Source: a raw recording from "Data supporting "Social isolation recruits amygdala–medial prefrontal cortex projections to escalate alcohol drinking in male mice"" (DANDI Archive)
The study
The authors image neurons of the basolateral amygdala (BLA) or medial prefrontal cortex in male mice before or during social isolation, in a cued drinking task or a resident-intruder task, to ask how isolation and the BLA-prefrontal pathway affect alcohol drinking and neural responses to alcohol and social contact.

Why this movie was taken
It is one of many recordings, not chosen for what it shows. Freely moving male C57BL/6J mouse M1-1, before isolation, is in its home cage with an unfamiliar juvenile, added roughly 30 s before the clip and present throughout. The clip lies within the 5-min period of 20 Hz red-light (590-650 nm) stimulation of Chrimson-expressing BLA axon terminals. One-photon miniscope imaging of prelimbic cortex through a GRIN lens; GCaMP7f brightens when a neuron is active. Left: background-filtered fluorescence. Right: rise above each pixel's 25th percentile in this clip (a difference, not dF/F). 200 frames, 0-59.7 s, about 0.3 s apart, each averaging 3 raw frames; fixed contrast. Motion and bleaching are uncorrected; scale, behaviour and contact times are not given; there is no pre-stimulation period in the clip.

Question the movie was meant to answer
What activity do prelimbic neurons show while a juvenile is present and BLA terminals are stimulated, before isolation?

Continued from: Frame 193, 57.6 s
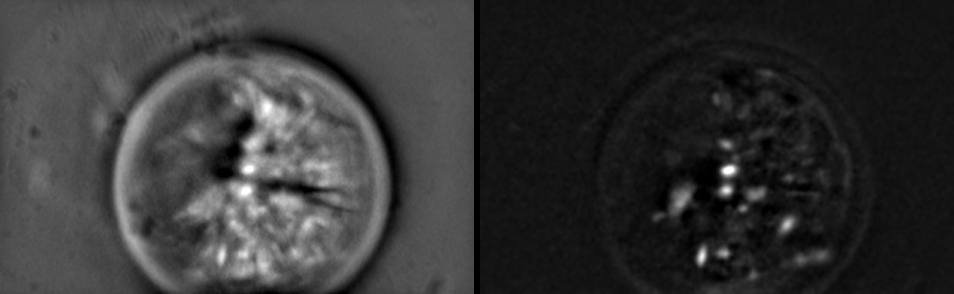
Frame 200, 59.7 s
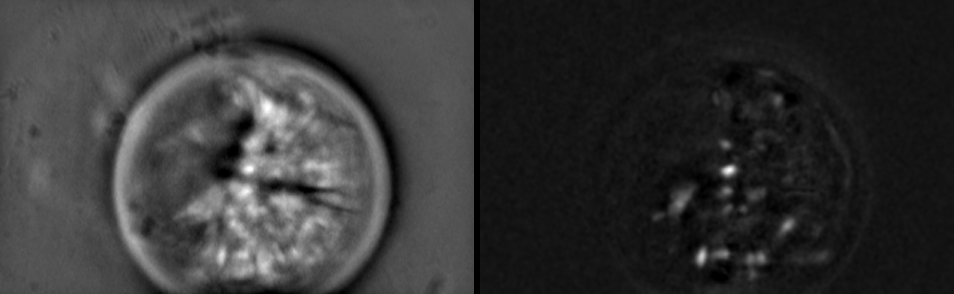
Prelimbic activity hands over once more as the clip ends, with the brief flanking activity fading and a lower-edge group switching on. The cells just above and below the strong central neuron dim smoothly over about 2 s, the lower one to half. That decline continues through changing tissue movement, supporting brief real firing followed by calcium clearance. The central neuron dims by only about a fifth, so it may still be spiking, although slow clearance of a large calcium load would look similar.

At the lower edge, the small cell beside the elongated neuron gains a sideways partner by 59.4 s, and a faint spot farther along becomes two peaks by 59.7 s. A separate upper-field cell is clear from 59.1 s. Vessel streaks weaken after 58.8 s, so calcium influx explains these gains better than movement, and local shared input is possible.

Across the minute, sparse, rotating ensembles accompany the juvenile and continuous BLA drive; without a pre-stimulation or juvenile-free comparison, neither can be named as their cause.

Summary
Prelimbic neurons combine excitatory input, including from BLA axons, with local inhibition. When they spike, calcium enters and GCaMP7f brightens, then dims as calcium is cleared. In this recording a typical signal takes about 3 s to fall by half, so brightness reports firing over the past several seconds. Throughout this minute a sparse, rotating subset was active.

At 0 s about ten somata stood out, including a central pair, a cluster below the vessels and a strong rim cell. The cluster faded over several seconds, while the rim cell stayed strong until about 18 s and then wound down. Several separated cells lit within about 1.5 s from 12 s. New cells then took over in turn, including one beside the vessels that peaked near 16 s. A mild lull near 24 s gave way to staggered recruitment by 27.3 s. One upper-vessel neuron dominated from about 28 to 36 s, probably through sustained firing. Activity thinned modestly by 40.5 s. By 45 s most cells of the initial cluster had become active again, one after another, and activity spread out again by 49.5 s. From 54 s one central neuron dominated, with neighbours joining near 57 s and a lower-edge group at 59.7 s.

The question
The movie answers partly. With the juvenile present and BLA terminals stimulated before isolation, prelimbic neurons show sparse, heterogeneous activity: brief bursts, signals lasting many seconds and continual handover, without sustained population-wide activation. Frames at 0.0, 16.2, 27.3, 49.5 and 59.7 s show different active sets, yet the summed signal varies only modestly. Clustered onsets, as near 12 s and 57 s, are no tighter than expected by chance.

It cannot show what caused this activity. The clip has no pre-stimulation or juvenile-free period, and contact times are unknown. A recording from another mouse, with a juvenile but no stimulation, shows similar sparse turnover and slow decays, so stimulation is not needed for this pattern. The display compares each pixel with its own low level, so constant activation would be hidden and suppression is hard to detect; the brightest cells also reach the display limit, which flattens their peaks. Movement makes weak signals near vessels and the rim uncertain.

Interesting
1. Sites are reused. Three cells of the initial cluster, probably four, are bright again between 36 and 45 s in the same places to within about a pixel. The vessel-side cell that flashes near 5 s fires far more strongly at 34.5 s. Recurring ensembles could encode repeated social events. Confidence is fairly high for reuse of sites, low for meaning. Cell extraction aligned to contact video would test this.

2. Touching central neurons take turns. Activity passes from one to the next at 27-34 s, and again at 50-54 s, when one dims while its neighbour climbs. This could reflect separate inputs or local inhibition. I am fairly sure of the handover, unsure of the mechanism. Check whether these cells repeatedly alternate, then silence interneurons.

3. Calcium signals decay slowly. They halve in about 3 s, against about 0.3 s for GCaMP7f after brief responses in mouse visual cortex (PMC10060165). Tapering firing, large calcium loads or calcium buffering by the indicator could each slow them. Confidence is high for the slow decay, low for its cause. Simultaneous spike recording, or sampling faster than here after single spikes, would separate these.

